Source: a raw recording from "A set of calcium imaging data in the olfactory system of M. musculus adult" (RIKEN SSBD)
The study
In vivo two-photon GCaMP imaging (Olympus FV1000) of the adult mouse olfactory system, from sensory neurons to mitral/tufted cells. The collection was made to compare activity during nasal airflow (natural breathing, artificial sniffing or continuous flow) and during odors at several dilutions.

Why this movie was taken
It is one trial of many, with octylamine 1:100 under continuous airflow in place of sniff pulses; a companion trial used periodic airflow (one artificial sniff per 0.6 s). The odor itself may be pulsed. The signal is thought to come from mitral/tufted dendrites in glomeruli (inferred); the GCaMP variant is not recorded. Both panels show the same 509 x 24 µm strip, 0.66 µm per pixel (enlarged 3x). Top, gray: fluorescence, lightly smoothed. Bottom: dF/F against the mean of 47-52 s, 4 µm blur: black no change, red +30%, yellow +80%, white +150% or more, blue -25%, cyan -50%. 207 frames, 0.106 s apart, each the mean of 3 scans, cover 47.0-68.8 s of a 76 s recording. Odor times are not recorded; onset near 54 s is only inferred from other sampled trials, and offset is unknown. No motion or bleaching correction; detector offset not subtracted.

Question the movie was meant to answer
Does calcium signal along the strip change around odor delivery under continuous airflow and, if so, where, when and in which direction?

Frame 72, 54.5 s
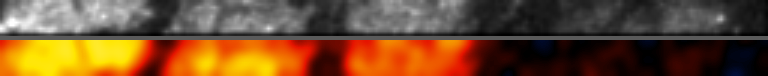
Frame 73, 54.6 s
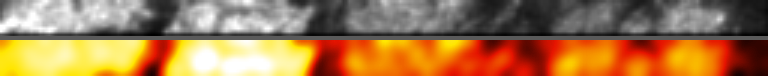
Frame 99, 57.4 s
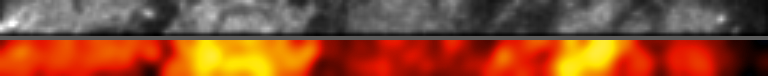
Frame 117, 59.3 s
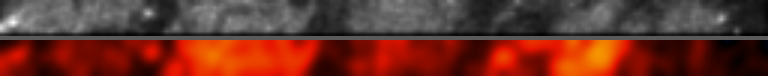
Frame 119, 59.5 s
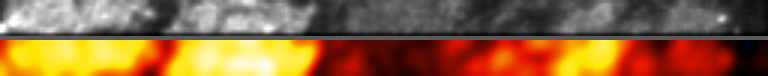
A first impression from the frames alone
A 0.6 s train of ten volleys under nominally continuous airflow, present only during the odor response. Calcium rises and empties every 0.6 s from 54.7 to 60.1 s, and the slow late elevation carries no such beat. The period matches the artificial sniff of the companion trial. The notes record the same period locked to a different onset in a repeat trial. Either odor is delivered in machine-timed pulses or a rhythm is gated by odor. If it is pulsed, the trial does not test steady odor input, which changes how a continuous-versus-periodic comparison should be read.

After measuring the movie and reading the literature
Pulsed odor, not brain rhythm, under steady airflow
In a trial labelled steady airflow, the smell-processing part of a mouse brain lights up ten times, once every 0.6 seconds, and the timing suggests that a machine puffed the odor rather than that the brain made the rhythm.

What cannot be tested comes first: no valve, odor-sensor, pressure or breathing record exists, and no blank trial. The rhythm is seen; its cause is inferred.

The rhythm is real. During odor the first two glomeruli and the strong distant one brighten ten times at 0.60 s intervals, falling only partly between peaks. A sinusoid explains about 94% of the detrended signal. Outside odor, across five glomeruli and two continuous trials, 19 of 20 tests show no significant beat; the exception is a pre-odor trace in the first glomerulus of this trial, one-twelfth the size of its odor beat and absent in the repeat. The same fit readily finds the beat outside odor in both periodic-airflow trials. Motion is below 0.1 µm SD in the main movie, and aliasing through the three-scan average would need an implausibly large fast signal.

The ordinary explanation fits best: the odor was puffed. The repeat trial starts 0.15-0.16 s later and its train is later by the same amount in five of five glomeruli; the lag from onset to train repeats within 0.015 s in four of five. The period matches the artificial sniff. Breathing or an intrinsic oscillator would have to copy the rig's clock, restart at odor onset and stop after ten cycles.

Could airflow have pulsed only with odor? The middle glomerulus, G3, argues no. In both periodic trials it beats with the distant glomerulus, within 0.03 s. In both continuous trials its weaker beat lies 0.25-0.28 s away, near opposite, in each half of the odor window and after correcting strip shift. Against a simple suppression story, G3's first response is an early rise with the first glomerulus, its peaks are irregular and its period in this trial fits 0.590 s. The strips also differ between conditions, so G3's identity is probable only. Valve pressure ripple remains possible. I put pulsed odor at about 88%.

The first reader's caution is therefore right for these two trials: the comparison is pulsed odor at nominally steady flow against pulsed flow, not steady odor against sniffing. That was probably intended: the record already warns that the odor may be pulsed, and the file is named for Figure 8/S8. The probable source, Iwata, Kiyonari and Imai 2017 (citation), could not be read. Mitral and tufted cells following odor pulses at constant airflow is established in PMC9145232.

What remains is an annotation of puff timing, plus G3's phase reversal as a lead from two trials per condition.

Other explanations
Airflow pulses gated on with odor, alone or with odor pulses: about 8%. For: same period as sniffs; trial-30 G1 has a trace before odor; no pressure record. Against: G3 is the clearest follower of sniffs (0.32-0.35 before odor) yet reverses phase and is weaker, 0.12-0.16 against 0.21-0.25 during odor. Limit: strips are displaced 12-18 px and resemble less (profile correlation 0.77-0.83), so G3 identity across conditions is probable only.

Intrinsic bulb rhythm released by odor: about 2%. For: odor-only. Against: rig-matched period, repeated onset phase, abrupt end, no beat on the high late plateau.

Own breathing sampling steady odor: about 1%. Against: would need to match 0.600 s and restart at odor onset in 2 of 2 trials. Inhalation-triggered delivery could fake the onset lock but not the period. Anesthetized mice in PMC9145232 breathe at 2.8±0.5 Hz.

Processing artefact: below 1%. The 3-scan mean cannot create a beat limited to odor. A faster rhythm (7.8, 11.1 or 17.2 Hz) could alias to 1.67 Hz, but the mean passes only 19-23%, so the source would need to exceed 2 dF/F at those rates, and would have to alias to the sniff period. The dF/F baseline sets scale, not rhythm; the 22 s excerpt contains the full train; the smoothing is spatial as described.

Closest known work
Nearest: PMC9145232 (opened). Odor pulse trains with blank valves holding airflow constant; mouse M/T cells couple to odor frequencies up to at least 20 Hz, more than to constant odor in a substantial portion. Same: M/T output follows machine-timed odor at constant flow. Differs: spikes and membrane potential, breathing mice, other odors and frequencies. Left as new for the finding itself: nothing beyond the pulse timing of this file; possibly the G3 phase reversal.
PMC7378796 (opened): cites Iwata 2017 for sniff-locked imaging signals and artificial nasal airflow; natural breathing, not odor pulses.
PMC13116878 (opened): patterned or unpatterned airflow evokes responses in about 50% of glomeruli at OSN axons; airflow-responsive mitral dendrites reach 80% in Iwata 2017; no odor pulses.
PMC8127944 (opened; abstract and reference passages seen): M/T imaging of odor plumes.
PMC3027679 (opened, a check, no passage matched; abstract): nasal flow uncoupled from respiration in rats.

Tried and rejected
Periodogram, harmonic fits and AR(1) surrogates outside odor: no beat in 19 of 20 tests; G1 before odor in trial 30 is the exception. Motion, saturation and repeated frames: negative in the main movie; registration unreliable in trial 31. Spline peaks for G3 were mixed (several per cycle), so its phase comes from fits; cycle averages and split halves on shift-corrected regions confirmed it. Aliasing checked. Unrunnable: blank trials, changed pulse period, odor and pressure recording. Source-paper searches failed; the last search was refused.

